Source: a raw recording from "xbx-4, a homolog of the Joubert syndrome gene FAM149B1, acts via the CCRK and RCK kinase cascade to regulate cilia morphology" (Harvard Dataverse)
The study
The authors study XBX-4, the worm homolog of the Joubert syndrome protein FAM149B1, in sensory cilia. They filmed GFP-tagged XBX-4 in AWA, amphid and phasmid cilia of live wild-type and dyf-18 mutant worms, to make kymographs and measure particle velocities. DYF-18 is the worm CCRK kinase.

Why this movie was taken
It is one of several recordings of AWA (olfactory neuron) cilia in the head of dyf-18(ok200) mutants. Grey is XBX-4::GFP, expressed from a gpa-4-derived AWA promoter (promoter and tag order inferred from the file name); dendrites and tissue autofluorescence may also appear. Single plane, one channel (488 nm), full field 512 x 512 px, 0.133 µm per pixel (about 68 µm across). 317 frames, 0.302 s apart, 0 to 95.5 s, each the mean of three raw frames taken 100.7 ms apart. No stimulus is recorded; age, immobilisation and orientation are unknown. Lightly smoothed, fixed contrast (gamma 0.55), bright spots may clip, no bleach correction. Probably motion-aligned before deposit, so shifting black edges or whole-image jumps can be artefacts. The deposit includes recordings used for kymographs and ones set aside; which this is is not stated.

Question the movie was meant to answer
Where is XBX-4::GFP in AWA cilia of a dyf-18 mutant, and do any GFP particles move along them, in which direction and how fast?

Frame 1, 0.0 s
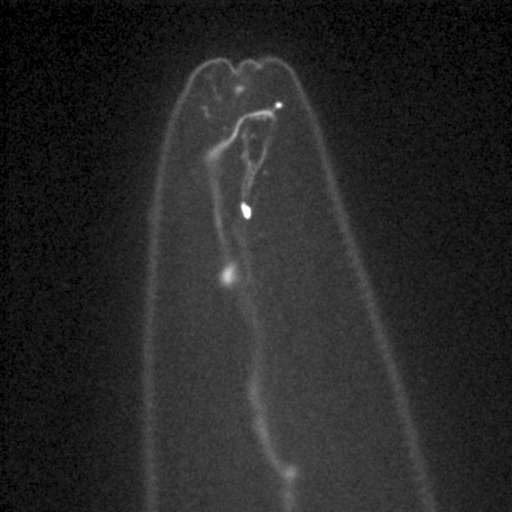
AWA is a left-right pair of olfactory neurons. Each sends a dendrite to the nose, where its cilium normally arborises within a sheath-glia pocket and displays odorant receptors such as ODR-10. Cilia are built and maintained by intraflagellar transport: kinesin-2 motors carry trains from base to tip, and dynein-2 brings them back. DYF-18/CCRK activates the MAK-like kinase DYF-5, and in other work loss of either elongates cilia (PMC9391949). This recording asks where XBX-4 sits without DYF-18, and whether it moves like transport cargo.

Here XBX-4::GFP enters the cilia but is unevenly distributed. An intense, clipped deposit, probably a ciliary base, gives rise to a stalk of two close, nearly parallel strands that visibly part about 6 µm toward the nose. A defocused spot about 9 µm farther back is probably the partner's base; the broad dendrite runs up to it, and only a faint strand continues to the bright base, so which dendrite serves which cilium is unclear. The process leaving the partner's base bends sharply and merges, at least in projection, with the outer of the two strands, so the two could even be one looping cilium. Just beyond that meeting point is a compact bright spot, perhaps XBX-4 held at a ciliary tip. Few, long strands fit the mutant, but one plane may miss branches. One frame cannot reveal movement. In other work on AWA, transport trains were seen in the primary stalk and very rarely in thin branches (PMC11593760), so the stalk is the likeliest place.

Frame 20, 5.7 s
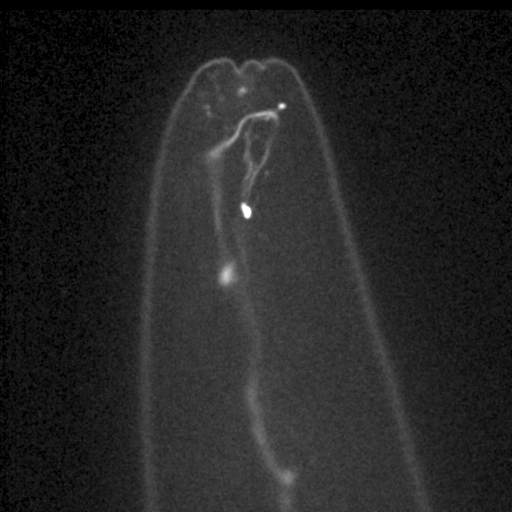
XBX-4 keeps the same distribution over these six seconds: the intense deposit at the ciliary base, the partner's defocused base and the compact spot near the meeting point all persist, and no discrete particle travels along the strands. These are therefore lasting accumulations rather than passing trains, though a steady pool can still exchange molecules with the cilium unseen.

In other *C. elegans* cilia, intraflagellar transport trains move at roughly 0.5–1.3 µm/s, so one could travel 3–7 µm in this interval. Followed frame by frame, neither cilium shows such a track. Six seconds is short, and cargo only slightly brighter than the filled processes would still be lost, so this is weak evidence against transport so far.

The head itself tilts slightly: the nose and the compact spot shift 0.3–0.5 µm one way, while the posterior dendrite and body wall shift by a similar or larger amount the other way and the dendrite slips about half a micrometre backward. This is probably residual worm movement around an alignment centred near the bright base, so the spot's shift is not ciliary transport.

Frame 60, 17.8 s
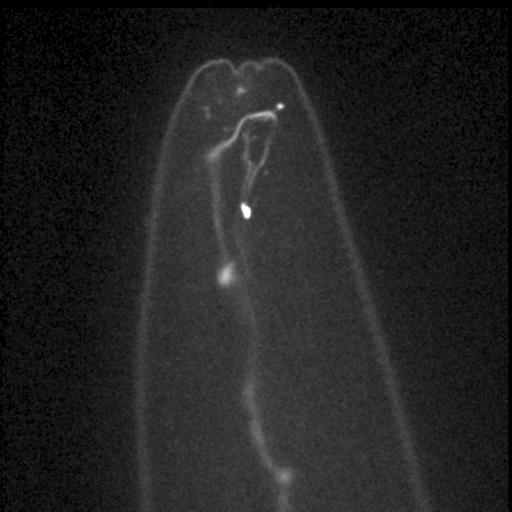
XBX-4 remains held in the same places for another 12 s, and the ciliary arbor keeps its shape: the clipped deposit at the base, the partner's base and the compact spot near the nose neither empty nor split, and the fork neither grows nor retracts. The small knots on the inner branch and the speck beside the outer one also stay put, so they are probably local thickenings, crossings or fragments of other branches rather than moving trains.

At worm transport speeds known from other work, a train could travel about 6–16 µm in this time, comparable to the roughly 13 µm from the bright base to the meeting point. Followed at the full frame rate, no signal makes that journey in either direction. The spot has therefore persisted long enough to look like a retained pool, and any cargo passing by would have to be faint against the filled strands.

The nose and the posterior dendrite now shift slightly the same way relative to the bright base, suggesting a subtle bend of the head. Faint flecks near the partner's bent process come and go, probably with focus and noise.

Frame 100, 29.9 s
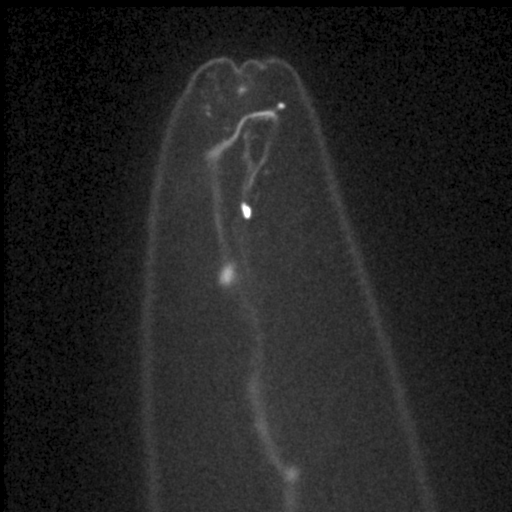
XBX-4 stays parked in both AWA cilia while the head behind them moves. The posterior dendrite, its swelling and both body walls swing about 1 µm to the same side, mostly in the first six seconds, and then hold roughly in place, whereas the nose and compact spot end within about 0.2 µm of where they were relative to the bright base. This is probably a small body bend or sliding under the immobilisation, made visible by alignment near the base. The swelling moves with the rest of the dendrite, so its shift is not XBX-4 being carried toward the cilium.

The base deposits and compact spot have now lasted 30 s, strengthening the case for retained pools, and the arbor neither grows nor retracts. The strands are fainter than at the start, but the bent process, the bases, the dendrite and the unlabelled-looking tissue around them have faded steadily too, so bleaching explains most of it, with a slight focus change on top, rather than XBX-4 leaving the cilia. No directed movement appears along either cilium at the full frame rate.

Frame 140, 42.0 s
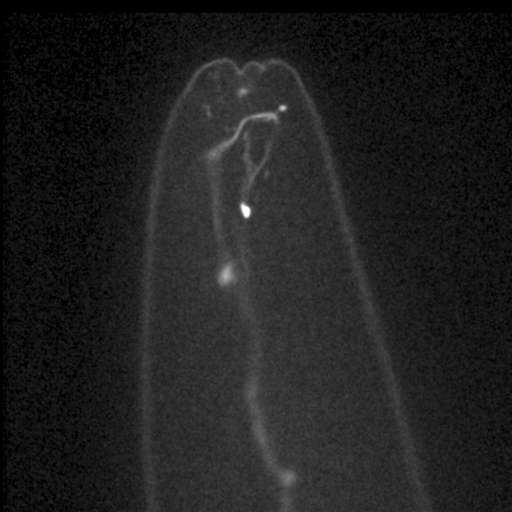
XBX-4 remains held in the same pools for another 12 s: the bright base, the partner's base and the compact spot neither empty nor split, and the fork and bent process keep their course. With 42 s now covered, these are lasting accumulations, though exchange of molecules within them would be invisible here.

The nose makes the clearest move. It swings to one side until about 36 s and then back by roughly 0.8 µm by 42 s, carrying the compact spot and the end of the bent process with it, so the spot is not being transported. The tissue behind the cilia settles more slowly: the posterior dendrite and both body walls drift about half a micrometre to the opposite side, and the dendrite with its swelling ends up roughly 0.6 µm farther behind the bright base. That gradual retreat, near 0.05 µm/s, is far slower than known ciliary transport and is shared by the whole dendrite, so it probably reflects the head tilting and stretching slightly.

The outer branch loses about a third of its contrast, most visibly near its far end, while the inner branch and the bent process hardly change. Bleaching would dim all of them, so the head's tilt has probably carried this branch partly out of focus. No particle can be followed along either cilium.

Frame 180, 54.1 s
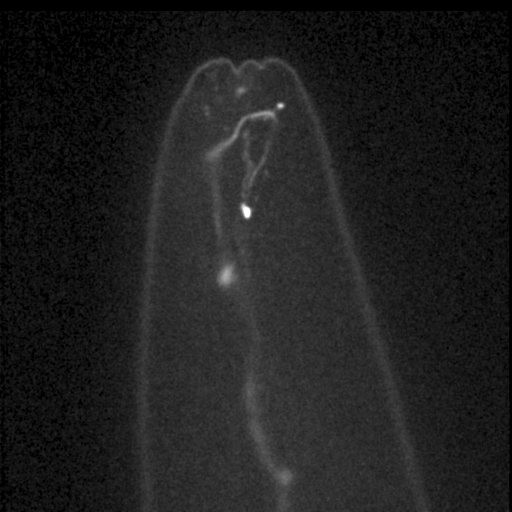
XBX-4 stays in the same lasting pools through 54 s, and neither cilium grows, retracts or visibly releases a particle. The partner's base keeps its distance from the bright base to within about 0.15 µm, and the compact spot moves with the bent process and nose rather than along a branch. That shared shift of roughly 0.4 µm, matched by a similar same-way drift of the posterior dendrite and body walls, again suggests a slight head bend around the aligned base.

The stalk below the apparent fork still carries its two closely parallel strands, about 0.8 µm apart, over much of its length. The AWA branches may therefore separate near the base and run side by side before diverging; a neighbouring branch crossing in projection is also possible. Their spacing does not change, so the stalk is neither splitting nor fusing. All the strands are dimmer than at the start, but so is the surrounding tissue, as bleaching would produce.

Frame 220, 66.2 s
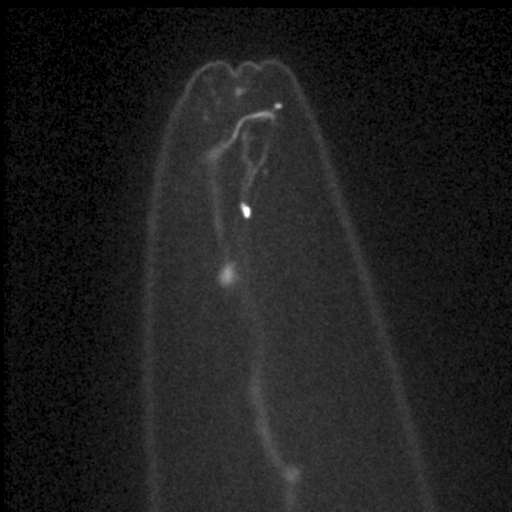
XBX-4 remains in its established pools through 66 s: both base deposits and the compact spot persist, the paired strands of the stalk still run side by side, and no particle can be followed along either cilium. The spot and the outer branch are dimmer. The spot and branch fade somewhat more than the tissue around them, so a focus shift on top of bleaching could explain it, and it is not good evidence for XBX-4 leaving.

The head swings again, mainly between about 58 and 64 s, when the posterior dendrite and body walls shift up to 1 µm to one side. The nose and compact spot first follow by about 0.2–0.3 µm, then turn back by roughly half a micrometre by 66 s while the posterior tissue holds its new position. Because the nose reverses independently, the worm is bending its head rather than tilting as a rigid body, probably through residual muscle activity. The dendrite and its swelling also move about 0.2–0.3 µm closer to the bright base, partly undoing their earlier retreat. This reversal favours slight stretch, shortening or tilt of the head over steady sliding of the dendrite.

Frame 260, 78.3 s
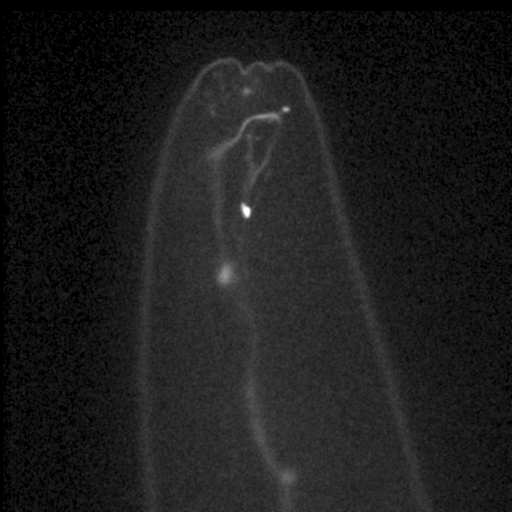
The worm flexes its nose, and XBX-4 rides along without redistributing within the cilia. After a brief lean one way until about 68 s, the nose swings roughly 1.2 µm the other way relative to the bright base between about 70 and 75 s, carrying the compact spot about 1 µm the same way. The spot and the end of the bent process also dip backward together by about half a micrometre, as that side of the nose would in a turn. The spot keeps its separation from the end of the bent process to within about 0.3 µm, so it is anchored in tissue rather than travelling. The posterior dendrite shifts the opposite way only near the end, by about 0.5 µm. This lag suggests a bend, probably residual head-muscle activity, rather than rigid tilting alone.

The arbor itself is unchanged. The stalk keeps its two parallel strands, the outer branch still reaches toward the meeting point, and the inner branch's knots sharpen and fade in place, as expected from small focus changes during the bend. The strands keep dimming slowly with the tissue around them. No directed particle can be followed.

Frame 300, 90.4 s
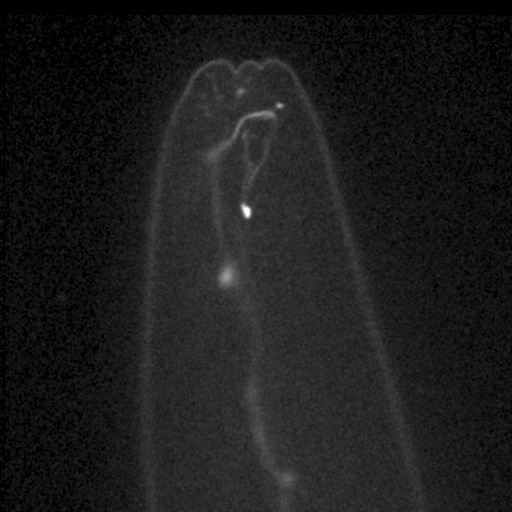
XBX-4 remains in its established pools through 90 s as the head bends beneath the aligned base. The nose swings about 1 µm sideways and the compact spot about 0.9 µm the same way, fastest in the first seven seconds and then more slowly. The spot also moves roughly half a micrometre forward, but the end of the bent process rises by nearly as much, as expected when the turn of the head that carries the nose sideways lifts structures lying off its axis. This is therefore probably passive movement rather than transport toward a tip. The posterior dendrite moves only about 0.1–0.2 µm sideways over the same period, so the nose is flexing on a nearly still head rather than the whole head turning rigidly.

The ciliary arbor keeps its shape. The inner branch with its knots, the outer branch and the paired stalk are all still present, slightly dimmer in step with the surrounding tissue, while the inner branch's curled end fades more, probably because it leaves focus. Nothing suggests XBX-4 redistribution or branch remodelling, and no directed particle can be followed along either cilium at the full frame rate.

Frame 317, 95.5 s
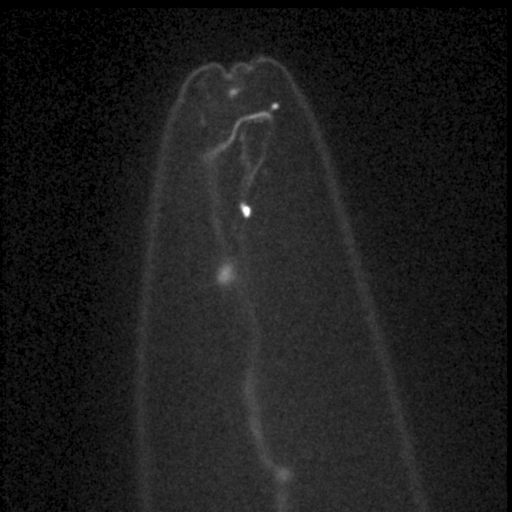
XBX-4 remains in its established pools to the end of the recording while the head flexes once more. Between about 90 and 95 s, the nose swings about 1 µm sideways and the compact spot about 0.5 µm the same way. The spot stays within about 0.2 µm of its earlier position relative to the end of the bent process, so it is carried with that tissue. The dendrite and its swelling come roughly half a micrometre nearer the bright base as one lip dips backward, suggesting slight head shortening, tilt or both.

Over 95 s, the movie shows that XBX-4 can enter AWA cilia without DYF-18 and persist at the bases and at a possible tip. Cilia, dendrite and background tissue all fade to a little over half their starting brightness, as bleaching would produce, so the dimming is not loss of XBX-4 from the cilia. With head movement corrected and every frame used, neither cilium shows a directed particle between about 0.3 and 1.5 µm/s; a train even a fifth brighter than the strand around it should have been visible. Dimmer trains, or transport in parts out of focus, remain possible. Nothing in this recording shows that the pools result from losing DYF-18.

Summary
AWA olfactory cilia depend on intraflagellar transport, and in other work loss of the DYF-18/DYF-5 kinase pathway elongates cilia (PMC9391949). In this dyf-18 mutant, XBX-4::GFP lies in the dendrite, in an intense deposit at one probable ciliary base and a broader, defocused one, probably the partner's base, about 9 µm farther back, along both cilia, and in a compact spot near the nose. One cilium has a stalk of two parallel strands that part about 6 µm from the base, and these stay resolved throughout, so its branches may separate near the base or merely overlap there. The other bends sharply and merges in projection with the outer branch. This distribution lasted from 0 to 95.5 s without visible growth, retraction or splitting of a pool. Cilia, dendrite and background tissue all faded together to a little over half, so bleaching explains most of the dimming, with small focus changes.

The tissue moved instead: the posterior head shifted about 1 µm between 18 and 24 s and again between 58 and 64 s, and the nose flexed between 36 and 42 s, between 70 and 75 s, and again after 78 and 90 s. The compact spot travelled with the end of the bent process, so its displacement is passive as far as can be seen.

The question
The movie answers this for localisation: XBX-4::GFP is present along AWA cilia without DYF-18, concentrated at both probable bases and a possible tip. For movement, this recording is negative. Motion-corrected kymographs at the full 0.3 s rate show no directed particle along the stalk, either branch, the bent process or the dendrite. A single train about a fifth brighter than the local strand, or repeated trains about a tenth brighter, should have been detected; fainter ones would not.

This is not a general effect of losing DYF-18. In three other recordings of dyf-18 AWA cilia from the same deposit, the same kind of kymograph shows repeated XBX-4::GFP tracks at roughly 0.5–1.5 µm/s, running toward the nose where the base is clear, and a wild-type recording shows weaker tracks toward the nose at about 0.7–0.9 µm/s. So XBX-4 can move in AWA cilia without DYF-18, and this worm's silence probably reflects dim or thin strands, poor focus, or the state of this animal. In other work AWA transport was seen in the primary stalk and very rarely in thin branches (PMC11593760), which would make strands like these poor places to see it.

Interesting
1. The compact spot sits about 1.5 µm beyond the end of the bent process and keeps nearly that spacing as the nose flexes. XBX-4 may be retained at a ciliary tip, or held in a shed vesicle near glia; AWA is known to pass vesicles carrying a tetraspanin to the sheath glia (PMC8492061). A hooked cilium in another dyf-18 recording ends in a bright ball, which favours a tip. The spot's persistence is certain, its identity is not. A membrane marker, a glial marker and photobleaching recovery would help.

2. The partner's cilium bends sharply roughly 16 µm from its base and runs to the other's branch. Long, curving cilia also appear in the other dyf-18 recordings, while a wild-type recording shows a bushy arbor on an arched stalk, so this could be mutant elongation, sheath-pocket shape or projection, or the two could be one looping cilium. The bend is clear, contact is doubtful. Z-stacks with separately labelled left and right cilia, compared with wild type and rescued worms, would test it.

3. The dendrite carries a persistent swelling about 35 µm behind the bright base. It could be cargo, a local enlargement or a crossing by the partner dendrite, and it moves only with the dendrite. I am fairly sure it lasts, but unsure what it is. A cytosolic filler, vesicle markers and Z-stacks would distinguish these.

